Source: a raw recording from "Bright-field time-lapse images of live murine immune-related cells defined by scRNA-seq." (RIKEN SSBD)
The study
The depositors filmed single live mouse cells, then isolated each with an automated cell picker and profiled it by single-cell RNA sequencing, which gave its type. One set covers three cell lines (T cell, leukemia, hematopoietic progenitor), the other primary blood mononuclear cells (CD4+ T, CD8+ T and B cells).

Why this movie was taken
It is one of many recordings pairing a cell's appearance over time with its sequenced type. This cell was assigned to the leukemia line; the lines were imaged as a mixture (inferred from the file name). Greyscale bright field, Nikon Ti2-E, 20x objective, one focal plane, no reporter: brightness is optical contrast and depends on focus. 30 frames, 1 min apart, 0 to 29 min. The field is a 32 x 32 µm crop, enlarged 4x from 100 x 100 px (0.08 µm per pixel as shown), so fine detail is limited. The crop appears re-centred on the cell in each frame (inferred), so travel cannot be read. Any other cell in view is of unknown type. No treatment is recorded; medium, temperature and substrate are unknown.

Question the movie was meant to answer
None is stated for this recording; a neutral one is what shape, outline and internal texture this cell shows over 29 min, and whether they change.

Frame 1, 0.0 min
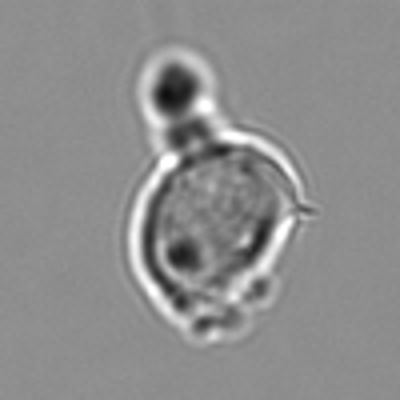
This is a single mouse leukemia-line cell, a suspension-type blood cell. In such cells generally, the plasma membrane lies over a thin actomyosin cortex, and a large nucleus leaves only a narrow rim of cytoplasm. Cortical tension normally rounds the cell, while local actin assembly pushes out ruffles and spikes. Where the membrane detaches from the cortex, pressure inflates a bleb. With no treatment recorded, the movie probes this cell's spontaneous behaviour over 29 min, before sequencing identified its type.

The cell is not simply round now. Its main body, about 13 µm across, keeps a smooth, taut outline along much of its edge, so the boundary appears intact there. At one end it carries a knob several micrometres wide on a broad neck, and at the opposite end a cluster of small lobes. A thin spike leaves one flank, perhaps a filopodium or retraction fibre. The finely granular interior probably includes the nucleus, though no nuclear border is clear. The dense round body inside could be a vacuole, a droplet or a bleb lying over the cell.

The knob is probably a uropod-like tail: a very faint streak runs on from it, directly away from the body, as a retraction fibre would. A large bleb or an attached fragment is not excluded. Small lobes like those at the other end fit either active blebbing or early apoptosis; one frame cannot separate them, but whether they retract will help.

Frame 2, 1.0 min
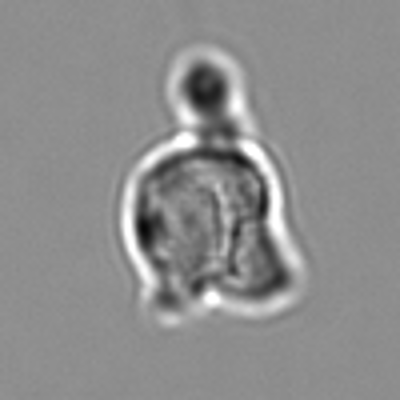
The cell is remodelling its surface within a minute, so its cortex is active rather than fixed. A broad, smooth-edged lobe, about 5 to 6 µm wide, now bulges from the flank and the end opposite the knob, where the spike and some of the small lobes had been. Only one small lobe remains clear beside it. Pressure may have driven cytoplasm through a weakened stretch of cortex to make a large bleb; the dark line across the lobe's base could be the old cell edge. Actin-driven protrusion is also possible, and so is the cell rolling to show another side.

A sharp crease now runs through the body, probably a membrane fold or the edge of an overlapping lobe, though it could be a nuclear border. The dense round body is no longer where it was; a dark patch at the cell's edge might be the same structure. The knob stays attached, so it is more lasting than the small lobes. Such rapid change fits active blebbing but does not exclude early apoptosis.

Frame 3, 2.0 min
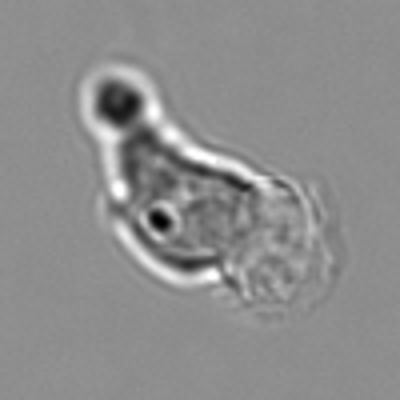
The cell has polarised, spreading a thin sheet at one end and drawing out behind it into a taper that ends in the knob. The sheet is about 8 µm across, has little edge contrast and carries fine arcs near its margin, so it is probably a flat, ruffling lamellipodium pushed out by branched actin and gripping a surface. The thicker rear keeps a strong outline, and its taper suggests actomyosin contraction there. This front-rear layout is typical of crawling leukocytes, although travel cannot be read here.

The knob now runs smoothly into the narrowed body, which favours a uropod over an attached fragment. The earlier broad lobe, which I read mainly as a pressure-driven bleb, may instead have been the start of this front. Such organised spreading makes apoptosis less likely, though a thin bleb remains possible.

The dense round body is sharp again in the rear half, so it is probably a persistent vacuole or droplet that had moved or lost focus.

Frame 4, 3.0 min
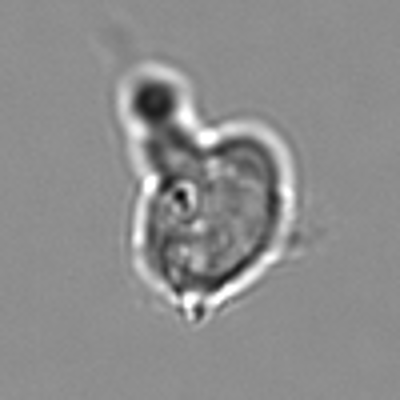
The cell has lost its spread front within a minute and pulled most of its volume into a compact body about 12 µm wide. A thick, high-contrast edge now bounds the end opposite the knob, where the flat sheet was. Branched actin there has probably disassembled or lost its grip, letting cortical myosin tension round the cell. The protrusion was therefore short-lived rather than a stable leading edge. A small pointed tip and a faint wisp on the flank may be remnants of it, or new protrusions.

The knob persists, now on a distinct neck with sharp notches where it meets the body. Bulging of the body beside the neck could make these, as could a contractile constriction. A faint streak beyond the knob is perhaps a retraction fibre, which would fit a uropod-like rear.

The dense round body now lies near the neck's base, its dark core smaller and irregular inside a ring. This suits a vacuole with contents, though a focus change could produce the same look.

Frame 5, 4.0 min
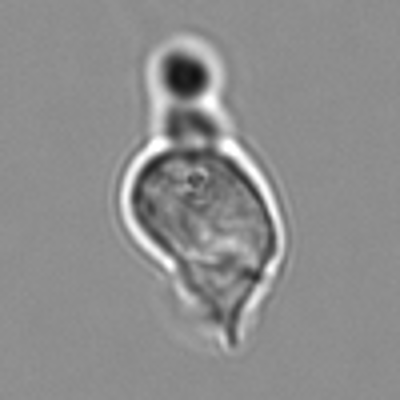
The cell has polarised again along the same axis, pushing out a new front opposite the knob. The small tip seen there has become a tapered, low-contrast extension about 6 µm long, with dark converging edges ending in a spike and a very faint veil to one side. Branched actin has probably rebuilt a thin sheet, with folds or bundled filaments making the dark edges. Protrusion is thus recurring at this end, so the last rounding was a pause rather than a loss of polarity.

The knob and neck now line up with the body's long axis, as a uropod would, and a faint streak still leaves the knob on the side away from the new front, as a retraction fibre would. A dark border crosses the neck's base and a pale gap separates neck from knob. Contractile constriction could cause this, as could a raised tail lying out of focus, so the border alone does not make the knob a separate fragment or small cell, though that remains possible.

The round body remains near the neck but is fainter, probably because it shifted in depth.

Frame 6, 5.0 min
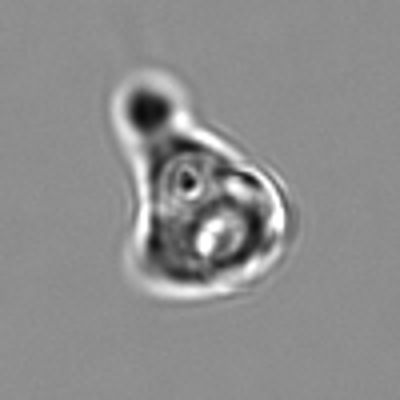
The cell has withdrawn its front a second time, shortening from about 24 to 18 µm from knob to opposite end and gathering into a compact, wedge-shaped body. As at 3 min, actin support there has probably been lost while cortical myosin pulled the volume in. Protrusion and retraction now look like a repeating cycle.

A strongly contrasted ring about 6 µm across, with bright spots inside, has appeared near the end that retracted, beside a bulging flank. It could be a lobe or ruffle folded up over the cell and seen end-on, perhaps from the withdrawn membrane. A large macropinosome or bleb is also possible; one plane cannot separate these.

The dark border across the neck's base and the pale gap have gone, and the knob now runs into the body along one concave side. This continuity again favours a uropod-like tail over an attached fragment. The dense round body stays on the knob side, sharply ringed, so its fading was probably due to focus.

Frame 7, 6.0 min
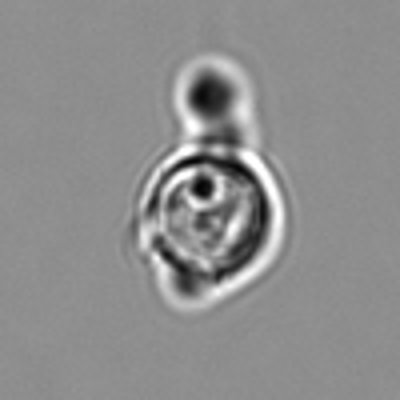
The cell has rounded its main body further, from a wedge to a near-circular shape about 11 µm wide, probably because cortical tension now acts more evenly with little protrusion opposing it. The concave flank that ran into the knob has filled out, leaving the knob on a distinct neck with notches on both sides. The body's dark border again crosses the neck's base, as at 4 min. Since this border comes and goes as the body rounds, it says little about whether the knob is a uropod or an attached fragment.

Opposite the knob, the cell has pushed out a blunt, smooth lobe about 4 µm wide, with a dark line across its base. This fits a bleb inflating beyond the old cortex, though it could be the start of another actin-driven front.

The bright-spotted ring has gone, which favours a transient fold or ruffle, although it may have left focus. A rounded inner contour, about 7–8 µm across, may be the nuclear border or an optical fringe. The dense round body persists near the neck.

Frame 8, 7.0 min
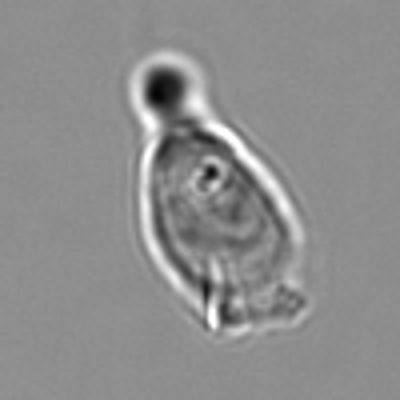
The cell has polarised a third time, drawing its round body into a pear shape about 23 µm long including the knob, with the broad end forward. Its new front, about 8 µm across, has a thin, irregular margin and a granular corner where the strong body outline fades. Branched actin is probably pushing out a low, ruffling sheet. A sharp line running several micrometres inward from the other corner may be a membrane fold or an actin bundle.

I read the smooth lobe at 6 min mainly as a bleb, but a front now occupies that end, as happened between 1 and 2 min. The lobe may therefore be an early stage of protrusion, perhaps a bleb that actin then filled.

The flanks now taper into the knob and the border across the neck's base is weaker, which modestly favours a uropod. The round body's dark core has shrunk and a smaller spot lies beside it, which suggests a vacuole with contents, or a change in depth as the cell flattened.

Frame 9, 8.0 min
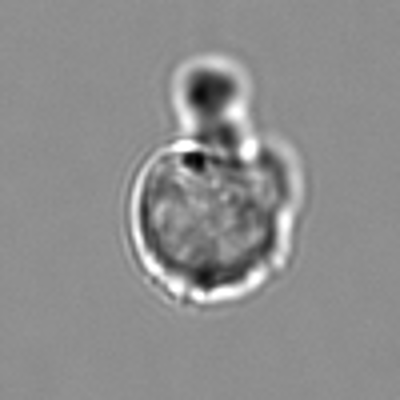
The cell has collapsed its third front, rounding the main body to about 13 µm across and shortening from roughly 23 to 20 µm including the knob. Loss of actin support with continuing cortical tension probably drove this, as in the earlier retractions. Small beads along the margin opposite the knob may be remnants of the withdrawn sheet.

A smooth, soft-edged lobe about 6 µm long now swells from the flank beside the neck, with a notch at its far end. It fits a bleb where the cortex has weakened as pressure rose, though an actin-driven bulge remains possible. Protrusion is thus not confined to the end opposite the knob.

The neck has lengthened and contains dark material, and the knob's core has broadened. This could be cytoplasm filling a uropod, but the body's border again crosses its base, so an attached fragment remains possible. The ringed round body is gone from its place; the dark patch beside the neck may be it, moved or defocused.

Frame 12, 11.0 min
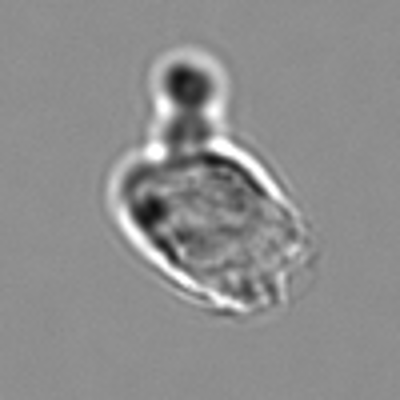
The cell is switching where it protrudes, rather than repeating one front-rear cycle. The flank lobe of 8 min was gone a minute later, as a bleb's would be, while a thin, textured fold about 5 µm across stood beside the neck on the other flank. By 10 min that fold had gone too, and a thin sheet about 11 µm wide had spread obliquely from the end away from the knob, bending the body. Branched actin probably built both.

Now the sheet has partly withdrawn. Its smooth margin has become short, jagged folds with a faint veil, fitting lost adhesion and ruffling, and the body is a slanted oval about 17 by 11 µm.

The knob has barely changed through this, and its neck shows a separate swelling between two constrictions. The front has moved off the knob's axis, so the knob is not setting where the cell protrudes. That fits a passive, trailing tail at least as well as an attached fragment, since a faint streak still ran on from the knob at 10 min, on the side away from the body. The dark body has stayed along one flank, supporting the 8 min patch being the same structure.

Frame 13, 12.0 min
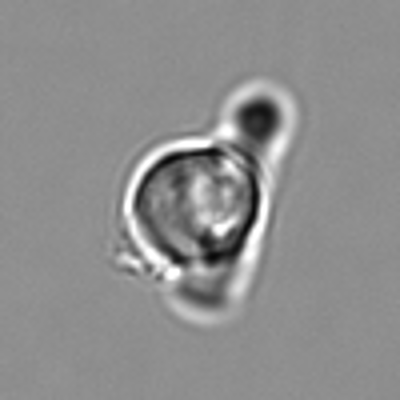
The cell has lost its oblique front and rounded up, its main body going from a 17 by 11 µm oval to a near-circle about 10 µm across. Adhesion and actin support have probably failed there, letting cortical tension pull the cell into a taller shape, which would explain the smaller footprint and strong dark border. A beaded wisp about 4 µm long on one flank may be what remains of the ruffled sheet.

A blunt, soft-edged lobe about 5 µm wide now projects beside the wisp, roughly opposite the knob. As at 6 and 8 min, it accompanies rounding, so cortical pressure inflating a bleb is plausible, though a raised, defocused protrusion could look similar.

The neck has shortened and lost its separate swelling, so that swelling was transient. The knob joins one flank smoothly, which favours a part of the cell over an attached fragment, although fine arcs at its base suggest folding or overlap. The dark patch near the lobe may be the earlier round body, but its identity is uncertain.

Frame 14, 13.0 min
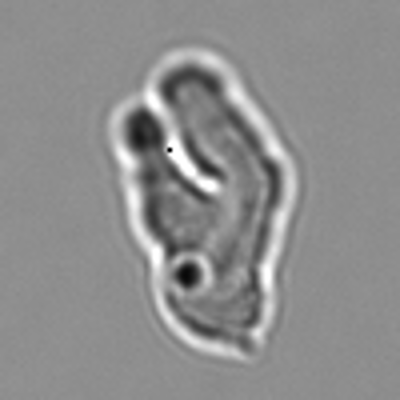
The cell has gone from rounded to stretched within a minute, its near-circular 10 µm body becoming a slab about 24 µm long and up to 11 µm wide. The heavy dark border has thinned and the interior looks evenly grey, so the cell has probably flattened as adhesion and actin-driven spreading overcame cortical tension.

Beside the knob, the cell has extended a second, broader arm about 6 µm wide, with a deep cleft between the two. Competing protrusions could split the end this way, as could a large bleb or the body folding around its tail. The other end is blunt, with one small pointed tip.

The small dark-cored knob is probably the same one, though one-minute gaps leave its identity uncertain. It now merges into the body through a widened neck with no border across it, which favours a part of the cell over an attached fragment.

The dense round body is sharply ringed again, so it probably persisted through its unclear phase at 12 min.

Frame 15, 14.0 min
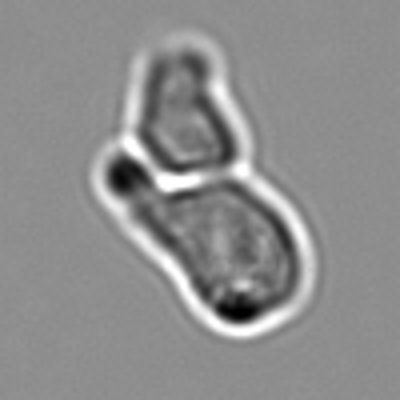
The cell has pinched itself at the waist, so the broad arm beside the knob is now a front compartment nearly cut off from the rest. The cleft that stopped midway at 13 min crosses nearly the full width, leaving only a faint grey bridge near one flank. The front part, about 10 by 7 µm, has its own dark border, while the larger part has gathered into a rounded mass about 11 µm wide. The combined footprint has hardly changed, at about 230 µm², so the same material has been redivided rather than added to. A ring of cortical actomyosin tightening around one cell, or a narrow adhesion gripping between two spread ends, could do this. A second cell in contact cannot be ruled out from this frame alone, but the arm was broadly continuous with the body a minute ago. Cytokinesis is unlikely, with no mitotic chromosome figure seen beforehand.

The front part lies on the knob's side of the body, so protrusion has swung round toward the tail rather than away from it. The knob stays joined to the larger part by a tapered neck, favouring a tail. A dark cap at the opposite pole is probably the dense round body, displaced to the edge as that part rounded, though the curved edge itself could look dark.

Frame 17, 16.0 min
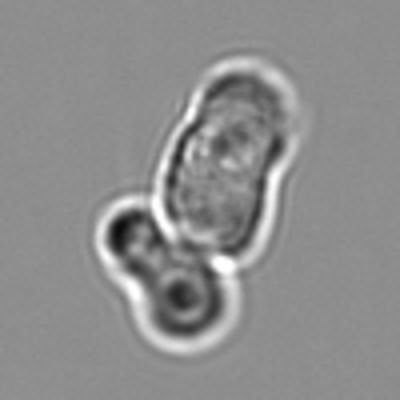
The cell has reversed its front-rear axis, moving most of its contents from the rear part, through the waist, into the new front on the knob's side. At 15 min the front part spread a jagged, ruffled margin, probably driven by branched actin, while the rear stayed about 10 µm across and a grey bridge about 3 µm wide crossed the cleft. Within the next minute the front part's footprint grew by about a third, to roughly 15 by 8 µm, and took on the granular texture. The rear, with the knob, lost nearly half of its footprint and shrank to a lobe about 6 µm wide. Contraction of rear actomyosin, with the front anchoring, could squeeze cytoplasm and perhaps the nucleus through, as in other crawling leukocytes. This reciprocal change fits one constricted cell, though two touching cells changing shape and height are not strictly excluded.

The knob has widened to about 4 µm and is still continuous with the lobe, so both now resemble a tail. The faint streak from the knob no longer points away from the body but runs back along the front's flank. That is what a tether would do if the body had swung past its own tail.

The dark cap has gone, and a ringed dark core lies in the rear lobe. It may be the persistent round body left behind, or simply this small lobe acting as a lens, since the knob has a similar dark core.

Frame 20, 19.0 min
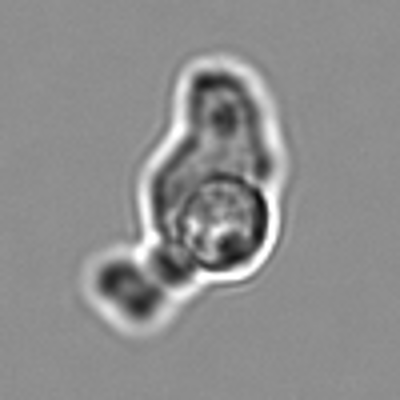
The cell keeps cycling between contraction and extension while its tail stays attached. By 17 min its front part had rounded to about 10 µm, probably as cortical tension overcame adhesion, leaving a short spike that may be a filopodium or retraction fibre. A minute later it had stretched to roughly 22 µm including a compact, spotted rear lobe, with the knob no longer distinct. Now the far end is narrow and blunt, and the knob reappears on a beaded neck, soft-edged as if raised out of focus.

A sharply ringed sphere nearly 7 µm across has formed beside the tail. Its coarse spots resemble those of the rear lobe at 18 min, so it could be that lobe rounded up or folded over the body. It could equally be the tall part of the cell body, perhaps holding the nucleus, left rounded while the front flattened. A bleb or large vacuole is also possible. It recalls the transient ring at 5 min.

The rear lobe lost its dark core by 17 min, which favours the lobe's own optics as the source of that core. A compact dark spot, about 1.5 µm across, sat at the waist at 18 min and is a better candidate for the persistent round body.

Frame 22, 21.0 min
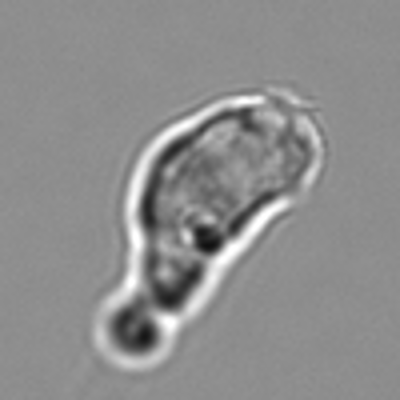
The cell has rebuilt a front-rear axis, first by redistributing its contents and then by spreading a new front. By 20 min the ringed sphere had gone and its granular texture filled an elongated body about 18 µm long. This makes a large vacuole less likely than a rounded rear region or folded lobe that relaxed back into the body. A small, soft lobe bulged beside the tail's base, perhaps a bleb raised by rear contraction.

Now that lobe is no longer separate, and the flanks taper smoothly into the knob, giving a total length of about 26 µm. At the opposite end, the strong outline gives way to a thin, ruffled margin about 8 µm across, where branched actin is probably pushing out a sheet. The faint streak beyond the knob, which ran beside the front at 16 min, now trails behind it, away from the front. The body, tail and probable retraction fibre have thus realigned along a new axis. This favours a uropod-like tail, although an attached fragment could be dragged into the same position.

A sharply ringed dark core lies ahead of the tail with a fainter ring beside it, and a small ringed body already lay beside a dark one at 20 min. The darker is probably the persistent round body, perhaps with a smaller companion; the dark spot inside the 19 min sphere may have been the same structure.

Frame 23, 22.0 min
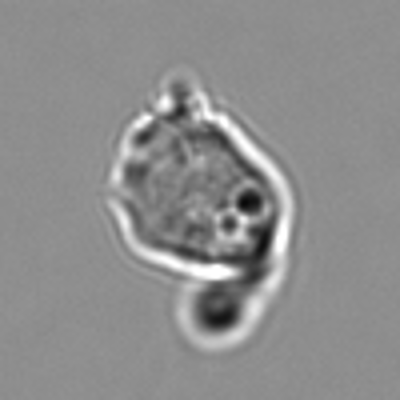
The cell has pulled in its rear taper and widened, probably as rear actomyosin drew cytoplasm forward while the front lost its alignment. The pear of 21 min is now an angular body about 14 by 12 µm, and total length has fallen from about 26 to 22 µm. The broad ruffled front has gone. A soft-edged nub about 3 µm wide, with beads at its base, sits roughly opposite the knob; it may be a small bleb or a raised remnant of the sheet. One flank keeps a weak, notched outline, so a thin margin may be spreading or folding there.

The knob has folded under the body, leaving a cleft on one side. On the other, the flank outline and dark material run unbroken into it, which again favours a tail, although overlap remains possible.

Two ringed bodies, about 2 and 1 µm across, now lie side by side near the tail's base. The smaller one recalls the spot at 7 min, so the cell probably carries a pair of vacuoles or droplets rather than one.

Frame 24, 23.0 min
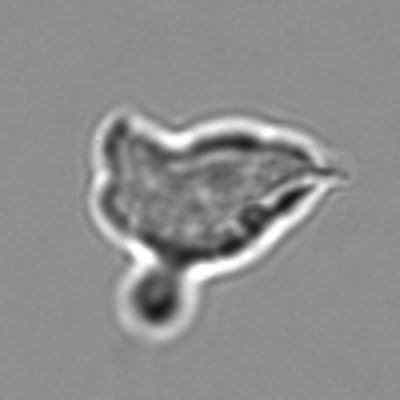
The cell has stretched across its tail axis: the angular body of 22 min is now a wedge about 19 µm long, blunt and two-lobed at one end and drawn to a point at the other. Local actin assembly may be extending both ends, or an adhesion may be holding the tip while cortical contraction tapers the body behind it. The tip ends in a fine spike 1–2 µm long, either a filopodium or a retraction fibre. A sharp line running inward from it is probably a membrane fold or actin bundle, and the concave flank suggests tension between the two ends. The soft nub has gone, as a bleb or remnant would.

The knob has unfolded and now projects from the flank near the blunt end, so the cell's long axis again ignores it, as at 11 min. That argues against a tail fixing polarity, but dark material runs through the neck with no border across it, favouring continuity with the body.

The two ringed bodies are no longer distinct. One faint, dark-rimmed body near the flank may be the larger, shifted in depth, so the pair remains tentative.

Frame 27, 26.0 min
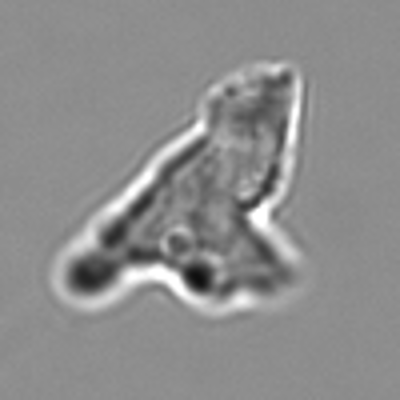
The cell has completed another round of contraction and re-spreading, and its new shape has three ends. The wedge withdrew its spike and became an oval, with bright folds opposite the knob that were probably gathered membrane. By 25 min it was a sphere about 10 µm across, as cortical tension probably outweighed adhesion. Within the next minute it extended to about 25 µm including the knob, and its thinner border and even grey interior suggest flattening.

Branched actin is probably spreading the front opposite the knob, where the margin is thin and beaded. A second corner beside the tail ends in a soft, ruffled edge, separated from the front by a sharp cleft. It may be a competing protrusion or a raised fold.

At 25 min the neck again held a swelling between constrictions, as at 11 min; now it is a smooth taper, which favours a deformable tail.

Beside the base, a ringed body about 2 µm across and a denser one lie together, supporting the 22 min pair, though the denser one could be a thickened cell edge.

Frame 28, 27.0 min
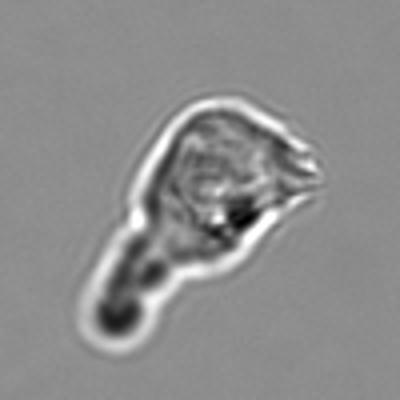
The cell has withdrawn both of its competing ends and gathered its volume into a body about 12 µm across, probably because cortical contraction again outweighed adhesion. The heavier border and coarser interior suggest it has thickened. The cleft has gone, and one pointed tip now lies between the positions of the earlier front and corner, oblique to the tail. Its converging ridges, about 3 µm long, are probably membrane folds or actin bundles, either gathered during withdrawal or held by a remaining adhesion.

The tail has become a sleeve about 9–10 µm long, with a dark strand running to the knob. Rear contraction could have squeezed cytoplasm into it, and this continuity favours a deformable tail, although an attached fragment remains possible.

A dark oval about 2 µm long now sits in the sleeve. It could be one of the paired bodies carried into the tail, or the neck swelling seen before. The irregular dark mass with bright spots along the flank may be the other body or folded membrane, so the pair is not confirmed.

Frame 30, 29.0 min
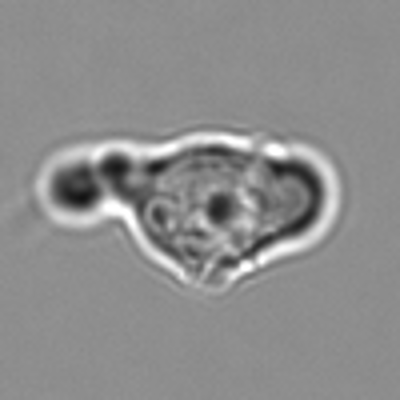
The cell has drawn its long tail sleeve back toward the body, then moved its protrusive activity again. By 28 min it was a smooth oval about 17 by 11 µm, with the knob on a short neck and a pointed tip opposite, probably because rear contraction returned cytoplasm to the body. Within the next minute a smooth, rounded lobe about 8 µm wide replaced the tip, probably a bleb pushed out by pressure. A thin, folded corner now on one flank is more likely an actin-driven ruffle.

Two dark bodies, one sharply ringed, lie inside the main body at both times, supporting the 22 min pair. The neck also holds a separate dark bead, so the oval at 27 min was more likely a neck swelling than one of the pair.

Over 29 min this cell repeatedly extended and rounded without settling on a front. It shows no progressive fragmentation, making apoptosis unlikely. A faint streak still trails from the knob on the side away from the body, so the knob is most likely a deformable, uropod-like tail ending in a retraction fibre. Without a membrane or cytoplasmic label, an attached fragment is not strictly excluded.

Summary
This leukemia-line cell repeatedly shifted between protrusion, probably driven by actin assembly, and rounding, probably driven by cortical myosin tension. It spread thin, ruffled fronts opposite its knob at 2, 4 and 7 min and pulled each one in within about a minute. From 8 min it also protruded elsewhere: from a flank, obliquely at 10–11 min, across its tail axis at 23 min and at competing ends at 26 min. Between rounds its main body gathered into a near-sphere about 10 µm across (6, 12, 17 and 25 min). Smooth lobes, probably pressure-driven blebs, appeared at 6, 8, 12 and 29 min, mostly during contraction.

At 13–16 min the cell reversed its axis. It extended an arm beside its own tail, pinched at the waist with almost no change in total footprint, and passed most of its volume into that arm. This fits one constricted cell better than two. The knob stayed through nearly all of this, most likely as a deformable tail ending in a retraction fibre. The cell therefore breaks symmetry easily but did not stabilise a front. Without fragmentation or progressive shrinkage, apoptosis is unlikely.

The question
The movie partly answers it. The shape changes clearly and repeatedly: rounded with a knob (0, 12 min), wedge-shaped (5 min), elongated and aligned with the tail (21 min), and lobed at several places (29 min). The outline alternates between a smooth, heavily bordered edge and thin, ruffled or beaded margins (2, 7, 21 min). The interior stays granular, with one or two dark ringed bodies and passing folds or rings (5, 19 min), but it shows no lasting trend. Texture is answered least well because focus and cell thickness also alter it. The nucleus was never identified. One cell cannot show what is typical: of three other recordings of this line, one shows a similar tailed, ruffling cell and two show mostly round cells with small, short-lived protrusions.

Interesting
1. A faint streak leaves the knob in most frames of 0–8 min and 20–29 min, usually on the side away from the body. At 16 min it instead ran beside the new front, as a tether would if the body had swung past its tail. The knob is probably a uropod on a retraction fibre; in T cells with the kinase ROCK inhibited, such a tail can stay attached to the substrate while the body moves on (PMC2808253). Support is moderate to good, though whether the streak is anchored is unseen. Test: image membrane dye, cytoplasmic GFP and ezrin with substrate-level focus, photobleach the knob to see whether GFP refills it, and cut the fibre.

2. Smooth lobes preceded ruffled fronts at the same end (1–2, 6–7 min), although other lobes simply disappeared. Actin may fill some blebs and convert them into fronts, or the two may simply alternate; other migrating cells can use both protrusion types together or switch rapidly between them (PMC3989058). Confidence is low to moderate, with two cases at one-minute intervals. Test: film membrane and F-actin every second, with Arp2/3 or myosin II inhibition.

3. A dark ringed body, later apparently a pair (20–22, 26, 28, 29 min), persists while the cell deforms. These could be vacuoles, lipid droplets or engulfed material. Persistence is moderately likely, identity unknown. Test: z-stacks with lysosome, neutral-lipid and DNA dyes.

